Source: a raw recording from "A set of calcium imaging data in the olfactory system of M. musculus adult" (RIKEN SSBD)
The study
In vivo two-photon GCaMP imaging at several stages of the adult mouse olfactory system, comparing activity during nasal airflow (natural breathing, artificial sniffing or continuous flow) and during odors at several dilutions.

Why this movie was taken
It is one recording of a series, not chosen for what it shows. A tracheotomized living mouse gets artificial sniffing (about 0.6 s per cycle, inferred) and guaiacol 1:1000 (inferred from the file label) for 12 s. Onset near 55 s, hence offset near 67 s, is inferred, not recorded. GCaMP3 reports calcium in olfactory bulb mitral/tufted cells, inferred to be dendrites in glomeruli. Both panels show the same 187 x 32 µm strip, 0.66 µm per displayed pixel. Top: fluorescence (gray). Bottom: dF/F against the 48-53 s mean, blurred by 4 µm: black no change, red +30%, yellow +80%, white +150% or more, blue -25%, cyan -50%. Frames are 0.101 s apart, each the mean of 3 scans (about 6 per sniff), covering 48.0-75.9 s of an 81 s recording. No motion or bleaching correction; detector offset not subtracted.

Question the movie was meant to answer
Does calcium in this strip change around the odor exposure, when and where, and does any signal follow the sniff cycle?

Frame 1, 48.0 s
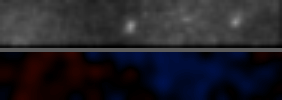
Mitral and tufted cells, the output neurons of the olfactory bulb, fill this narrow strip with GCaMP3-labelled processes, probably apical dendritic tufts in one or more glomeruli. In the mouse bulb, each glomerulus collects axons from sensory neurons expressing the same odorant receptor. Their glutamate excites the tufts, while local interneurons hold back both the axon terminals and the tufts. Calcium enters the dendrites through synaptic receptors and voltage-gated channels, so GCaMP3 reports excitation indirectly and lags it. The tracheotomy separates breathing from nasal airflow, letting artificial sniffs set the rhythm at which air, and later guaiacol, reaches the epithelium. Airflow alone can drive some sensory neurons, so activity before odor need not be zero.

About 7 s before the inferred odor onset, the strip is near its resting calcium level. Diffuse fluorescence fits densely packed fine neurites, and two compact spots, several micrometres across, are probably thick dendrites cut across or small cell bodies; their resting brightness alone does not show activity. One side of the strip sits slightly above the baseline mean and much of the other slightly below. This could reflect local sniff-driven or spontaneous calcium, but noise or slight tissue movement could do the same, and one frame cannot reveal a sniff rhythm.

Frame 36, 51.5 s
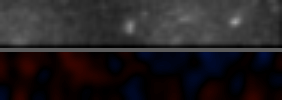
The mitral and tufted dendrites stay near resting calcium, but one group of tufts is already following the artificial sniffs weakly. In the tuft region between and around the two compact profiles, GCaMP3 signal swings by about 3% either side of the baseline mean, a little more at its brightest neurite, with low points near 48.6, 49.2, 49.8, 50.5 and 51.0 s. That 0.6 s spacing is the inferred sniff period. The rest of the strip carries the rhythm only faintly, so the shifting asymmetry between its two sides, and the dip near 49 s, partly reflect which moment of the sniff is caught.

Airflow is thought to entrain sensory neurons even without odor, at least partly through mechanosensation (PMC7378796), so each sniff probably releases a little glutamate onto these tufts. Trace odor in the air is an alternative. The two compact profiles stay in place, their sideways motion at the sniff rhythm being under about 0.1 µm. That argues against large tissue movement, although a slight axial shift of the brain with each sniff could still add to so small a signal. No sustained rise or spreading response precedes the inferred odor onset.

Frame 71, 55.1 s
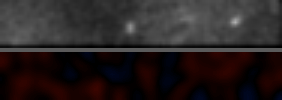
The mitral and tufted dendrites are still at resting calcium as the inferred guaiacol onset arrives, apart from the small sniff-following pulses of the tufts between and around the compact profiles. Those tufts peak near 51.9, 52.5, 53.1, 53.6, 54.2 and 54.8 s, reaching about +3-8% at the brightest neurite, and fall slightly below baseline in between. The pulses neither grow nor shrink consistently as 55.1 s approaches, so airflow-linked input looks steady and weak. Elsewhere the faint patches that come and go hold no place and show little of the rhythm; noise and slow baseline drift of a few percent explain much of them.

The absence of a larger response at 55.1 s does not mean these glomeruli ignore guaiacol. Odor must still be drawn in by a sniff, cross the mucus and start the sensory neurons' cAMP cascade before glutamate reaches the tufts, and GCaMP3 adds its own lag.

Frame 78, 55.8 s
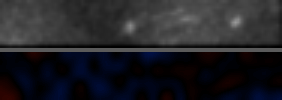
The mitral and tufted dendrites show no guaiacol response yet, although 0.8 s, a little over one sniff, has passed since the inferred onset. The tufts between and around the two compact profiles complete one more small pulse: GCaMP3 signal dips to about -5% near 55.3 s, rises to a few percent above baseline at 55.5-55.7 s, and is back near baseline by 55.8 s.

This cycle matches the earlier sniff-period pulses in size, place and duration, so it probably reports airflow-driven input with no added odor drive. Its fall over two or three tenths of a second is possible for the sensor, because GCaMP3 releases calcium with a half-time near 0.13 s at 37 °C (PMC4630588). Slight tissue movement with each sniff could still contribute to so small a change. Odor may not yet have reached the epithelium, perhaps because the true onset is later than inferred, or these glomeruli may receive little guaiacol-driven input.

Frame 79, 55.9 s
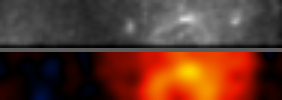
The mitral and tufted dendrites on one side of the strip have begun a strong calcium response, about 0.9 s after the inferred guaiacol onset. Within one 0.1 s step, GCaMP3 signal climbs from near baseline to roughly +20-75% across about 75 µm, a width typical of one mouse glomerulus, while tufts at the far end stay at rest. The sniff or two just before probably carried enough guaiacol to make sensory axons release glutamate together, so many tufts depolarize and admit calcium at once instead of passing a wave along. The rise starts from the low point of the sniff rhythm seen before odor, where the next small pulse was due, which suggests that a sniff set its timing.

The rise peaks on a fine neurite between the two compact profiles, which gain relatively little and hold their positions. That, with the quiet far side, argues against movement or a focus shift. A weaker rise beyond the first compact profile could be a neighbouring glomerulus, the edge of this one, or out-of-focus light. My suggestion that these glomeruli receive little guaiacol-driven input now looks wrong for this region.

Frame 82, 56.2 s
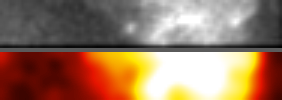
The mitral and tufted tufts of the responding glomerulus are driving their calcium response towards a high level, with GCaMP3 exceeding +150% through much of its core by 56.2 s. The climb is steepest up to 56.0 s and then seems to slow, although the core saturates the map and hides its true peak. Glutamate release from sensory axons probably still outpaces calcium removal, and GCaMP3's own kinetics stretch the rise.

The tufts brighten largely in place: the fine neurites lead, a small pocket among them lags, and the border beyond the second compact profile stays sharp, as expected at a glomerular edge. On the other side, the flank beyond the first profile climbs to roughly +50-70% along a slanted border. Its outward shift may just be growing amplitude, not spreading excitation; a weaker neighbouring glomerulus or out-of-focus light both fit.

The far end is now slightly above baseline, perhaps from scattered light or weak input. These moments cover only half a sniff, so they cannot show whether the strong odor-driven signal keeps the rhythm of the small pulses before it.

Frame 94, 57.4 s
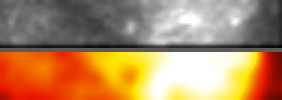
A second group of mitral and tufted dendrites, at the far end, has joined the response. Their GCaMP3 signal stays near +10% until about 56.6 s, then climbs in successive steps to roughly +35-50% by 57.4 s, while fine neurites there grow more distinct. The sliver just outside the strongly active glomerulus stays dim, and the far end keeps rising when the core dips at 57.0 s, so my suggestion of scattered light no longer explains this signal. A separate glomerulus is more likely. Its later, slower rise could come from sensory neurons less sensitive to guaiacol, needing several sniffs, or from early inhibition.

In the first glomerulus, the tufts keep calcium high but dip near 56.4 and 57.0 s, recovering after each. That 0.6 s spacing is the period of the small pulses before odor, so each sniff probably still delivers its own volley, now riding on a high plateau that the saturated map flattens. The flank beyond the first compact profile dips at the same times, which fits shared input or out-of-focus light from this glomerulus.

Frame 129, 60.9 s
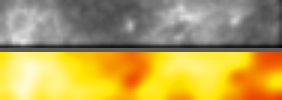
The first glomerulus's fused calcium plateau breaks up into pulses that follow the sniffs, while the two strongly responding glomeruli trade places. In the first glomerulus, GCaMP3 in the mitral and tufted tufts rises and falls every 0.6 s: its core peaks sink from above +150% to about +120%, and its troughs from about +130% to +63%. Averaged over each sniff, it falls by more than a third. Far-end tufts instead climb from roughly +40% to about +120% by 59.0 s and to about +135% by 60.9 s at their core, with smaller pulses, revealing neurites around dark round pockets, perhaps unlabelled cell bodies.

Sniff-driven glutamate volleys probably now leave gaps in which calcium is cleared. Opposite trends in the averages argue against bleaching or falling odor delivery alone. Sensitive sensory neurons may adapt, or local interneurons may suppress their release, while less sensitive neurons still recruit the far end.

The flank around the first compact profile pulses weakly in time with the first glomerulus. Beyond the second profile, a small patch rises steadily to about +75-85% by 60 s without pulsing: perhaps a third glomerulus, since the compact profiles hardly shift.

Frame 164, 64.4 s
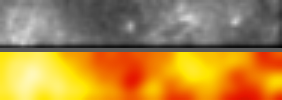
The far-end glomerulus has stopped gaining calcium and now carries the strongest signal, while the first glomerulus keeps pulsing with each sniff on a sinking level before the inferred guaiacol offset. Far-end mitral and tufted tufts, averaged over a sniff, hold GCaMP3 near +135% at their core until about 62 s, then ease to roughly +120%, with pulses of about 10-20%. In the first glomerulus, every 0.6 s pulse is large: at the core near the brightest neurite, peaks fall from about +118% to +86% and troughs from about +60% to +44%. Its margins swing lower.

The decline is steady across sniffs, so the input of each sniff is probably weakening through adaptation of sensory neurons or presynaptic inhibition, perhaps more slowly at the far end. Weakening odor delivery or bleaching could now add to both declines. The brightest neurite stands out at pulse peaks and fades between them, as expected if it gains the most calcium, so focus shifts are not needed to explain it.

The patch beyond the second profile stays near +70-80% without pulsing while its neighbour swings, favouring a separately driven tuft group.

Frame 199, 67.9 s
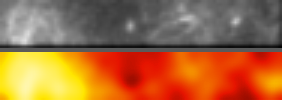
Both main glomeruli lose calcium gradually, and the far end then turns abruptly upward near the inferred guaiacol offset. In the first glomerulus, mitral and tufted tufts still pulse every 0.6 s, with core GCaMP3 peaks falling from about +80% to +66-75% and troughs from about +35-45% to +27%. Far-end tufts, averaged over a sniff, sag from about +120% to +100% at their core, with a lowest trough near +83% at 67.6 s. They then rise again, to about +110% across the glomerulus, within about 0.3 s.

Adaptation of sensory neurons, inhibition, slightly weaker odor delivery or bleaching could all contribute to the shared slow decline. The upturn at 67.6 s comes 11.8 s after the response began, close to the 12 s exposure, so odor removal may have started it. The quick recovery rules out bleaching as the main cause of the far end's sag.

The flank around the first compact profile sinks with both glomeruli, while the non-pulsing patch beyond the second profile fades only slightly. Persistence itself is unsurprising, because odor may linger in mucus.

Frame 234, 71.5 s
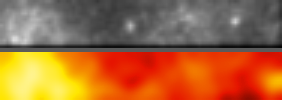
Calcium rebounds in both main glomeruli once the inferred guaiacol exposure should have ended. Far-end mitral and tufted tufts raise GCaMP3, averaged over a sniff, to about +130% at their core by 69.2 s, with peaks above +140%, then ease to about +100% by 71.5 s. The first glomerulus's pulses grow with every sniff, their core peaks from about +66% to +92% and their troughs from +27% to +43%, and they keep that size to 71.5 s. Tissue around the first compact profile rises and sags more like the far end.

The rebound begins about 12 s after the response did, so odor removal is its likely trigger. Activity after odor offset is known in mouse mitral and tufted glomerular dendrites (PMC13066794) and in neurons around glomeruli (PMC3578271). Here, relief from inhibition or from sensory-neuron adaptation, while lingering odor still drives each sniff, would fit; the movie cannot separate them.

The far end loses its gain while the first glomerulus keeps its own, so the two follow different input. Calcium this high for seconds needs continuing drive, because GCaMP3 releases calcium with a half-time near 0.13 s at 37 °C (PMC4630588).

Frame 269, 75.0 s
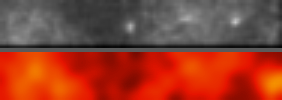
The far-end glomerulus is finally losing its drive, about 5-8 s after the inferred guaiacol offset, while the first glomerulus keeps pulsing at full size. Far-end mitral and tufted tufts lower GCaMP3 signal sniff by sniff, from about +100% to +55% at their core when averaged over each cycle, still rippling every 0.6 s. GCaMP3 alone would dim much faster than this, so sensory input is probably fading gradually as odor clears, although adaptation or inhibition could add to it.

The first glomerulus shows no such decline: its core peaks stay at about +93-100% and its troughs at about +41-44%, so its sniff average holds near +70%. The patch beyond the second profile eases only to about +55%. The compact profiles remain sharp, so a general focus shift or bleaching is unlikely. If the far end's sensory neurons are less sensitive, as its late recruitment hinted, they should drop out first as odor thins, while sensitive inputs still answer every sniff.

The flank around the first profile sinks to about +28% on average, in step with the far end, although its small pulses keep closer to the first glomerulus's timing. It may mix signal from both.

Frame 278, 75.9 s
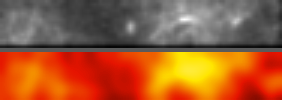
The first glomerulus's mitral and tufted tufts go on pulsing with calcium at the sniff period, without fading, about 9 s after the inferred offset. GCaMP3 signal at their core jumps from about +40% at 75.0 s to +95% at 75.2 s, falls to about +40% by 75.6 s, then recovers to +96% by 75.8 s. Each sniff probably brings residual odor that triggers a volley of glutamate, with clearance and inhibition between volleys. Only about 3% of swing either way appeared with the same rhythm before odor, so airflow alone is an unlikely driver of pulses this large.

Far-end tufts pulse less strongly, peak about 0.1 s earlier in the cycle and keep fading. The patch beyond the second profile does not pulse measurably, and the compact profiles change less than the tufts around them. Differing timing and a still patch argue against movement of the whole strip, and the fall, halving in about 0.17 s, is within GCaMP3's reach (half-time near 0.13 s at 37 °C, PMC4630588). The brightest neurite stands out at each peak, which fits its larger calcium gain, though a small sniff-linked axial shift cannot be excluded.

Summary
Sensory neurons expressing one odorant receptor send their axons to shared glomeruli, where glutamate excites mitral and tufted cell dendrites and local interneurons restrain both partners. GCaMP3 reports the resulting dendritic calcium with a lag. From 48.0 to 55.8 s, the tufts stayed near rest, but those between the compact profiles already pulsed by about 3% either way every 0.6 s. At 55.9 s, about 0.9 s after the inferred guaiacol onset, these tufts responded abruptly, passing +150% by 56.2 s across a probable glomerulus. Their plateau soon broke into sniff pulses whose average sank for about 10 s, to roughly +50% at the core by 67.9 s. Far-end tufts, probably a second glomerulus, rose mainly from 56.6 s to about +135% near 62 s, then sagged to about +100% by 67.6 s. Both then rebounded, about 12 s after the response began. The far end peaked near 69 s and fell to about +55% by 75.0 s, while the first glomerulus kept swinging between about +40% and +95% to the end. Lingering odor probably sustained this late activity.

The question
The movie answers this clearly for time and place. Calcium is near rest at 55.8 s, rises abruptly in one glomerulus at 55.9-56.2 s, and has joined at the far end by 57.4 s. It stays raised to 75.9 s, with a rebound from 67.6 s. Guaiacol is the likely cause: three repeat trials show the same sequence, but stimulus times are inferred and no odor-free trial is available. Signal does follow the 0.6 s sniff cycle: weakly before odor, then strongly in the first glomerulus and less at the far end, in all four trials. In each of them the response also starts at the same part of the cycle, just before a pulse peak. No sniff trace is available, and a small sniff-linked movement may contribute, but regional differences in timing and a patch that does not pulse argue against movement as the main source.

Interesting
1. Neighbouring glomeruli differ in timing: one responds abruptly, the other builds over seconds, and within each sniff the far end peaks about 0.1 s earlier. Differences in receptor sensitivity, odor arrival or local inhibition could produce this. I am confident of the delay, which recurs in every trial, but not of its cause. A guaiacol concentration series, with calcium imaged in sensory axons and then in tufts during local GABA-receptor block, could separate them.

2. Calcium rebounds about 12 s after the response starts, briefly at the far end and lastingly in the first glomerulus. Odor removal may relieve inhibition or adaptation. I am confident of the rebound, which occurs in all four trials, and moderately confident that offset triggers it. Varying exposure length with a recorded valve signal would show whether it follows offset, and GABA-receptor block would test disinhibition.

3. A patch beyond the second profile rose to about +80% and stayed raised without pulsing, beside a strongly pulsing glomerulus. It could be a third glomerulus or a separately driven tuft group, and its return in repeat trials makes drift unlikely. Confidence in its identity is low. A wider three-dimensional scan and labelled sensory axons would identify it.

